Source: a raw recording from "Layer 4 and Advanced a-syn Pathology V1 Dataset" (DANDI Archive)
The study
Alpha-synuclein preformed fibrils, which seed Lewy-like aggregates, were injected into mouse primary visual cortex (V1), and neuronal calcium was later imaged there in vivo. This mouse, Thy1-jRGECO1a 1229, belongs to the advanced-stage set, here 13 months after injection. The file does not say whether it received fibrils or was a control.

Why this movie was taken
It is one of many runs collected to follow V1 activity; this excerpt was not chosen for what it shows and may be uneventful. The run is labelled DG, read as drifting gratings; stimulus times are not stored. Two-photon imaging of jRGECO1a, a red calcium indicator in excitatory neurons that brightens when they fire; it does not label aggregates. Left: fluorescence, fixed contrast. Right: same field, dF/F above each pixel's 30th percentile in this clip, black 0% to white +41%; fine speckle is noise, embossed edges are tissue motion. Raw rate 10 Hz, 4 frames averaged, so 0.4 s per movie frame; 150 frames, 0 to 59.6 s (raw frames 95-694 of 1500). Frames are rigidly aligned and smoothed in time and space, so brief or fine events are blurred. Bleaching is uncorrected; spatial scale is not recorded; the view may be rotated or mirrored.

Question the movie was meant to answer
What calcium activity, if any, occurs in this V1 field during a visual stimulation run, and where and when?

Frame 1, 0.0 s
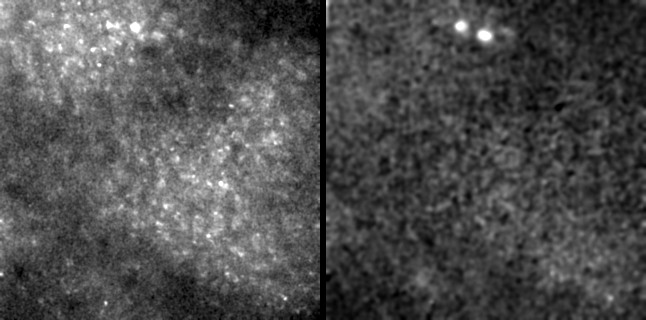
This is a patch of mouse visual cortex in which excitatory neurons carry jRGECO1a. When a neuron spikes, voltage-gated channels admit calcium, the indicator binds it and brightens, and pumps and buffers then clear the calcium over hundreds of milliseconds or longer. In healthy V1, many of these cells fire to edges drifting in a preferred direction, and inhibition keeps the responding set sparse. Seeded alpha-synuclein can disturb synapses and excitability in other work, but this animal's treatment is not given and aggregates are unlabelled, so the run can show only who is active and when.

At the start, strong activity is sparse. Two neighbouring compact sites near one edge of the field are far above their own baselines, at or near the dF/F ceiling; one coincides with the brightest spot in the fluorescence view, the other with a dimmer spot beside it. They could be two cell bodies, or processes of one cell cut by the imaging plane. Since they are elevated in the first frame, their onset is unseen, and a grating response cannot be told from spontaneous firing. The rest of the tissue is not at baseline either: the whole field sits about 11% above its reference level, and about 15% in the opposite corner. An elevation this broad could be shared neuropil calcium, but indicator that has not yet bleached would look the same. The dim bands in the fluorescence are probably shadows of overlying vessels or uneven labelling, not silenced tissue.

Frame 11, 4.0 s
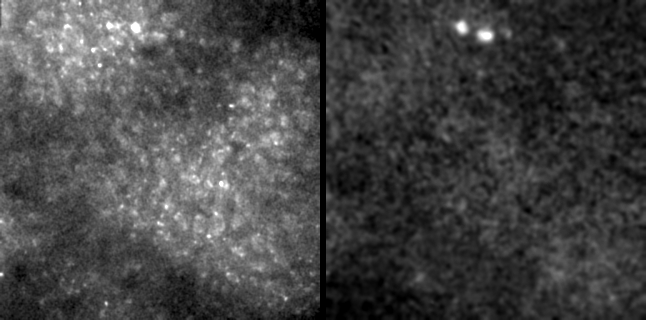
The same two sites hold their calcium high for the whole four seconds, with no visible return to baseline. In Thy1-jRGECO1a mice the signal halves within about 0.2 s after a visual response [PMC6181368], so one burst before the clip would not explain this. Repeated firing probably keeps refilling these cells or processes with calcium; slow clearance in a stressed cell, or a slow focus shift, would look similar. Both sites remain near or above the dF/F ceiling, but the second is not clipped in the fluorescence, where it stays roughly 50-57% above its later baseline, so no large swings are hidden there. A weaker spot just beside them does change: it rises to about 12% above the tissue around it at 1.6-2.4 s and is fading by 4.0 s. It may be a neighbouring cell giving a small transient, or another part of the same one.

Elsewhere, no compact site shows a clear transient. The whole field brightens slightly around 2.4 s, then falls from about 12% to 9% above reference by 4.0 s, too uniform to assign to particular cells. Many small bright puncta in the fluorescence rise no more than the tissue around them; they may be lysosomal indicator, which accumulates in jRGECO1a-expressing neurons in other work and does not respond to calcium [PMC4846379].

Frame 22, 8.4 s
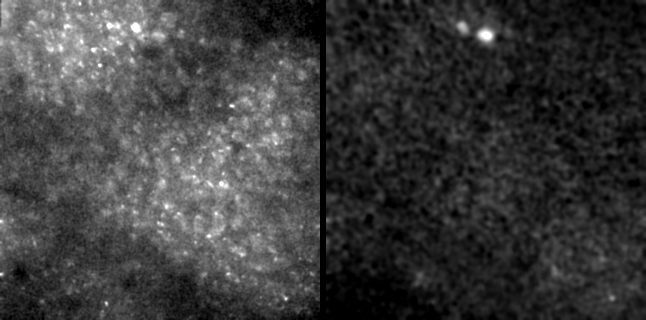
The two active sites are now uncoupling. Calcium falls at the one matching the brightest fluorescent spot: its dF/F drops below the display ceiling by about 4.8 s and is clearly lower, though still raised, at 8.4 s. Its neighbour dips slightly around 4.8 s, then stays at or near the ceiling. A decline over seconds is slower than jRGECO1a's usual decay, so the first site is probably firing less often rather than stopping abruptly. The divergence favours two separate neurons over processes sharing one cell's spikes, although dendrites can differ locally and clipping hides part of the comparison. Uniform bleaching cannot explain it alone; a slight focus shift could.

The rest of the field shows no recruited population. The diffuse neuropil signal drifts slightly lower by 8.4 s, which could be less synaptic and axonal activity or bleaching. A tiny punctum near the far corner is faintly raised, too weak to call firing.

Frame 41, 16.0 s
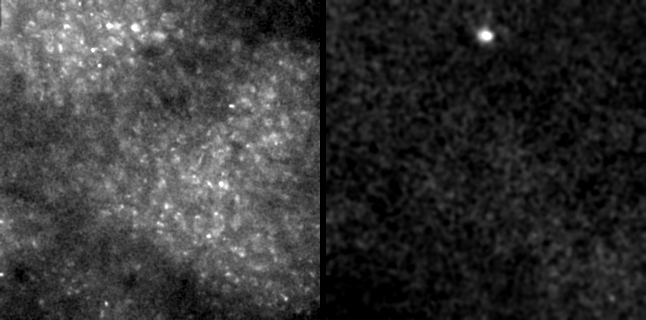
The first active site has finished its decline while its neighbour stays loaded with calcium. At the site matching the brightest fluorescent spot, dF/F is faint by 9.6 s, barely visible at 10.8 s and level with the surrounding tissue from about 12 s, with no rebound. The fall took roughly seven to eight seconds, which fits firing that tapered off or unusually slow calcium clearance. The spot's centre is clipped in the fluorescence, so it looks unchanged while its calcium signal falls; that it stays clipped still points to high indicator content or high resting calcium.

The neighbour stays at the dF/F ceiling. Its unclipped fluorescence runs about 40% above the surrounding tissue and is slightly higher, 46-48%, at 15-16 s, so its calcium has not started to fall. Focus drift shared by both becomes a weaker explanation, and separate cells a likelier one. Sustained firing or impaired calcium handling could hold it up; neither can be tied to alpha-synuclein or gratings here. The weaker spot beside it rises faintly again near 10 s.

The field as a whole is pulsing. It has brightened by one or two percent near 2.4, 6.4, 10.4 and 14.4 s, a regular 4 s beat on top of a slow fall. Other gratings runs of this dataset carry a 4 s beat and two spontaneous runs do not, so it probably follows the stimulus. The neuropil may be responding to each grating, but stray screen light could do the same.

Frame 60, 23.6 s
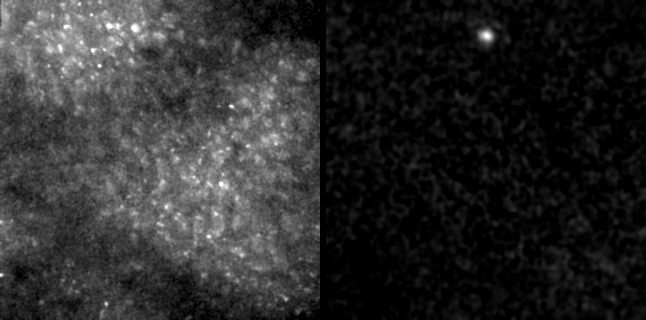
The last active site is now losing calcium. The fall begins around 17 s, although the dF/F ceiling hides it until about 20 s: its fluorescence drops from 46-48% above the surrounding tissue at 16 s to about 41% at 20 s and 34% at 23.6 s. It is still far above baseline, and the matching dim spot in the fluorescence has faded with it. A decline this gradual is too slow for jRGECO1a decay after one burst, so firing is probably thinning out, or a cell with poor calcium clearance is slowly recovering. Because this site follows the first one down, a slow focus drift passing cells at different depths deserves more weight again.

The first site shows no clear rebound, and no other neuron produces a transient. The field brightens weakly near 18.4 and 22.4 s, keeping the 4 s beat seen earlier, with a faint patch in the far corner at 18.4 s. Under that beat it dims from about 4% to 1% above reference. The loss is a similar fraction in bright and dim tissue, as bleaching would give, though a shared slow fall in background calcium is not excluded.

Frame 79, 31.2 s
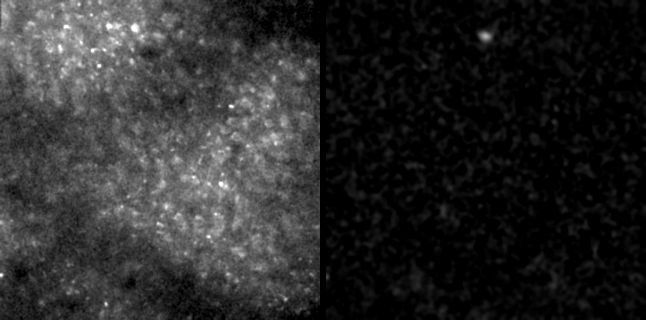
The last active site keeps losing calcium, and with it the field's only strong compact signal is fading. Its fall is stepped rather than smooth: it holds near 33% above the surrounding tissue until about 27 s, drops to about 24% by 29 s, recovers to 28% near 30 s and is back to 23% at 31.2 s. The decline has now run for about fourteen seconds, longer than the first site's seven or eight. A hold and a small recovery suit firing that thins out with short revivals better than calcium simply draining away, but the steps are only a few percent and noise or slight focus changes could make them. The site shows no reliable response to the field's 4 s beat, so it gives no support for a burst at each grating, although temporal smoothing could hide brief ones.

The first site stays quiet and no other neuron is recruited. The whole field brightens by one to two percent around 26.4 and 30.4 s, again on the 4 s beat, and falls back between. That is a shared event, either weak neuropil activity following the stimulus or stray screen light.

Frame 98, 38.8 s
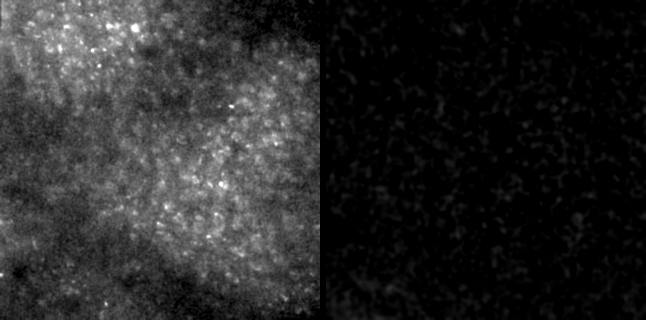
The last active site has now returned to baseline, leaving the field without a clear compact calcium signal. Its dF/F holds at 32.4 s, roughly level with 31.2 s, then drops by 33.6 s and is barely visible at 35.2 s. A residue of about 4-7% lingers above the surrounding tissue to about 38 s and is gone by 39 s. The whole descent took about 22 s, roughly three times the first site's. The brief hold could be a little residual firing or just noise, and it is too small to call a grating response.

Spiking that thinned out and stopped, with pumps then clearing the remaining calcium, fits this course; slow extrusion alone would too. The surrounding cells and puncta keep their pattern and sharpness in the fluorescence, which argues against a large focus shift, though a small one could still affect a compact structure.

The first site stays silent, and no other neuron is recruited. The field's 4 s beat continues with a brightening near 34.4 s and a very weak one near 38.4 s. Its strength varies from cycle to cycle, and no individual cell rises with it here.

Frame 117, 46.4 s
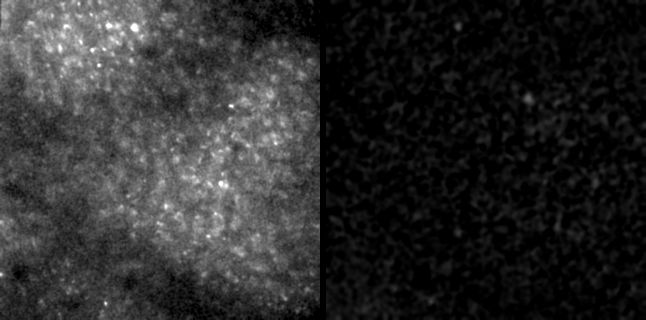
Two compact sites turn on in turn, the first clear onsets in this clip. The first site, matching the brightest fluorescent spot, rises from about 41.6 s, peaks near 15% at 42.4-43.2 s and is nearly gone by 44.4 s, with a faint return around 46 s. A rise and fall within about three seconds fits a short burst or train of spikes, unlike this site's earlier prolonged signal. A smaller spot touching it rises too at 42.8-43.2 s. A slight tissue shift could alter so bright a spot, but no unusual displacement accompanies the peak.

Then a new cell or process fires in the dim tissue between the two brighter patches. Its calcium starts up at about 44 s, peaks at 45.2 s about 25% above its surroundings and has fallen to 15% by 46.4 s, still well raised. That course fits a burst followed by partial clearance or weaker continued firing. No bright spot marks it in the fluorescence, so its resting indicator signal is probably low. The second early site stays quiet.

The field brightens from about 42 to 44.4 s and again near 46 s, longer than the usual pulse of its 4 s beat. Shared input or arousal could prolong it, but tissue motion near 44 s could too. The new site's peak falls between these rises. With no stimulus times, neither compact event can be tied to gratings.

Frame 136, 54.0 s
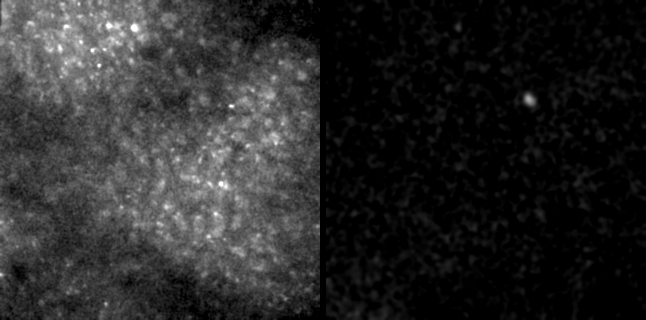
The newest active site, in the dim tissue between the two brighter patches, is now building up calcium. It stays weakly raised from 46.4 s, reaches its lowest point near 48.4 s at about 10% above its surroundings, bumps up briefly near 49.2 s, then climbs from about 50.4 s to its highest level yet, about 31%, at 54.0 s. It never returns to baseline, so some firing or residual calcium bridges the earlier burst and this climb. jRGECO1a rises within a fraction of a second of a burst, so a climb over three to four seconds probably reflects spikes arriving faster than calcium is removed. A small focus shift bringing the structure into plane could mimic it, though its surroundings look unchanged.

This slow ramp resembles, in reverse, the earlier sites' slow declines, hinting at seconds-long bouts of activity in single cells or processes. The first site shows only faint flickers near 50 and 54 s, and its neighbour stays quiet. The field brightens by about one percent near 50.4 s and is rising again at 54.0 s, on the same 4 s beat. The site's ramp runs straight through the dip between them, so its rise is not simply the field's.

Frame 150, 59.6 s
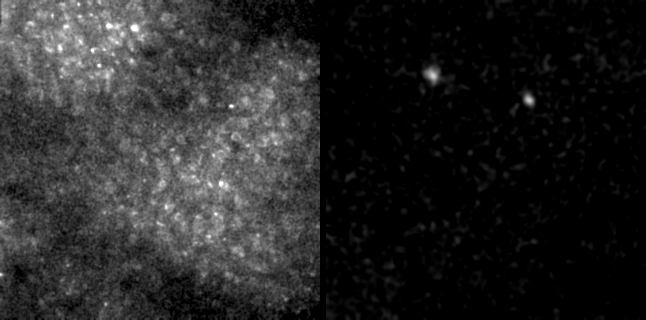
Another neuron or process has now switched on, at the margin of the bright patch that holds the first two sites but apart from both. Its calcium is at baseline at 58.0 s, rises to about 8% at 58.4 s and reaches about 30% above its surroundings at 59.6 s. This rise within two seconds, from a quiet baseline and in otherwise unchanged surroundings, fits the start of a burst or train of spikes better than a slow focus drift. Its start falls close to a pulse of the field's 4 s beat, but one coincidence cannot make it a grating response. The clip ends before its decay, so its duration is unknown.

The site in the dim tissue has almost stopped climbing and holds a near-plateau below the display ceiling, 30-37% above its surroundings from 54.0 to 59.6 s. Spike-driven calcium entry probably now nearly balances clearance, although slow clearance could also prolong it. The new onset leaves this plateau nearly unchanged, so the two are probably separate cells.

The field brightens weakly near 54.4 and 58 s. Through the clip, strong activity stays confined to a few compact sites, and no group of cells brightens together. What does repeat every 4 s is a faint whole-field rise of about the same absolute size in bright and dim tissue. Stray screen light would add such a constant; calcium in labelled neuropil would be expected to scale with brightness.

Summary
In V1 excitatory neurons, spikes admit calcium, jRGECO1a binds it and brightens, and pumps and buffers then clear it. Here that cycle is clear at four compact sites, each a cell body or process. Two neighbours are already strongly elevated at 0.0 s. The first, matching the brightest fluorescent spot, declines from about 4.4 s, reaches background by about 12 s, and gives one brief transient of about 15% at 42-44 s. The second holds until about 17 s, then falls in steps to background by about 39 s. A third site, in the dim tissue between the brighter patches, starts at about 44 s, peaks at 45.2 s, stays raised, climbs from about 50.4 to 54.0 s and nearly plateaus to the end. A fourth switches on at about 58.4 s and is still rising at 59.6 s. A weaker spot beside the first two rises briefly near 2 s. Seconds-long firing bouts probably explain the long signals, but slow clearance or small focus shifts could contribute. The whole field loses about 11% of its brightness in the first 40 s, by the same fraction in bright and dim tissue, as bleaching would give. On top of that it pulses faintly every 4 s.

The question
Partly answered. Strong calcium activity occurs but is sparse: two neighbouring sites at the field edge early (0.0 and 8.4 s, with only the second remaining at 31.2 s), a brief return of the first (42-44 s), then one in the dim tissue (from 44 s to the end) and one at the margin of the bright patch (59.6 s). None of these can be tied to gratings, because stimulus times are missing and none repeats reliably with the 4 s beat. The field-wide pulse of one to two percent probably is tied to the stimulus: a 4 s beat appears in this and three other gratings runs of the dataset and in neither of two spontaneous runs. It may not be neural, however, since here its absolute size is equal in bright and dim tissue, as stray screen light would be. A small neuropil response is therefore neither shown nor excluded, and smoothing could hide brief responses in single cells. The movie cannot separate spiking from slow calcium handling with certainty, or link activity to alpha-synuclein, since treatment is unknown and aggregates are unlabelled.

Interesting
1. Calcium stays high for many seconds, more than 30 s at the second site, although the signal in Thy1-jRGECO1a mice halves within about 0.2 s after a visual response [PMC6181368]. This could mean sustained firing or impaired calcium extrusion. In another seeded alpha-synuclein model, cortical transients grew larger but their decay was unaltered [PMC8643497], which favours firing over slow extrusion only weakly here. The long elevation is clear; its cause is uncertain. Cell-attached recording during imaging, with fast volumetric scans to exclude focus drift, would separate them.

2. The field pulses every 4 s. Neuropil in mouse V1 follows gratings more reliably than cell bodies do in other work [PMC5519560], so a population response is plausible. Against it, the pulse does not scale with indicator brightness here, whereas the slow dimming does; I moderately favour stray light for most of it. Repeating the run with the laser shuttered, and with the screen on but the eye covered, would decide.

3. The two early sites lie side by side and are both high at the start, but decline on different schedules, and only the first fires again at 42 s. They may be neighbouring cells sharing input, or compartments of one cell with different clearance. I moderately favour separate cells. A structural z-stack and repeated runs testing whether their onsets coincide would decide.

4. The first site remains the brightest fluorescent spot after its dF/F signal ends. It could be a cell with high indicator content, raised resting calcium or lysosomal indicator. Purely lysosomal indicator is unlikely, because that pool does not respond to calcium in other work [PMC4846379] and this site does rise again. Lifetime imaging with a calcium sensor suited to it, or post hoc staining for lysosomes and phosphorylated alpha-synuclein, would help.

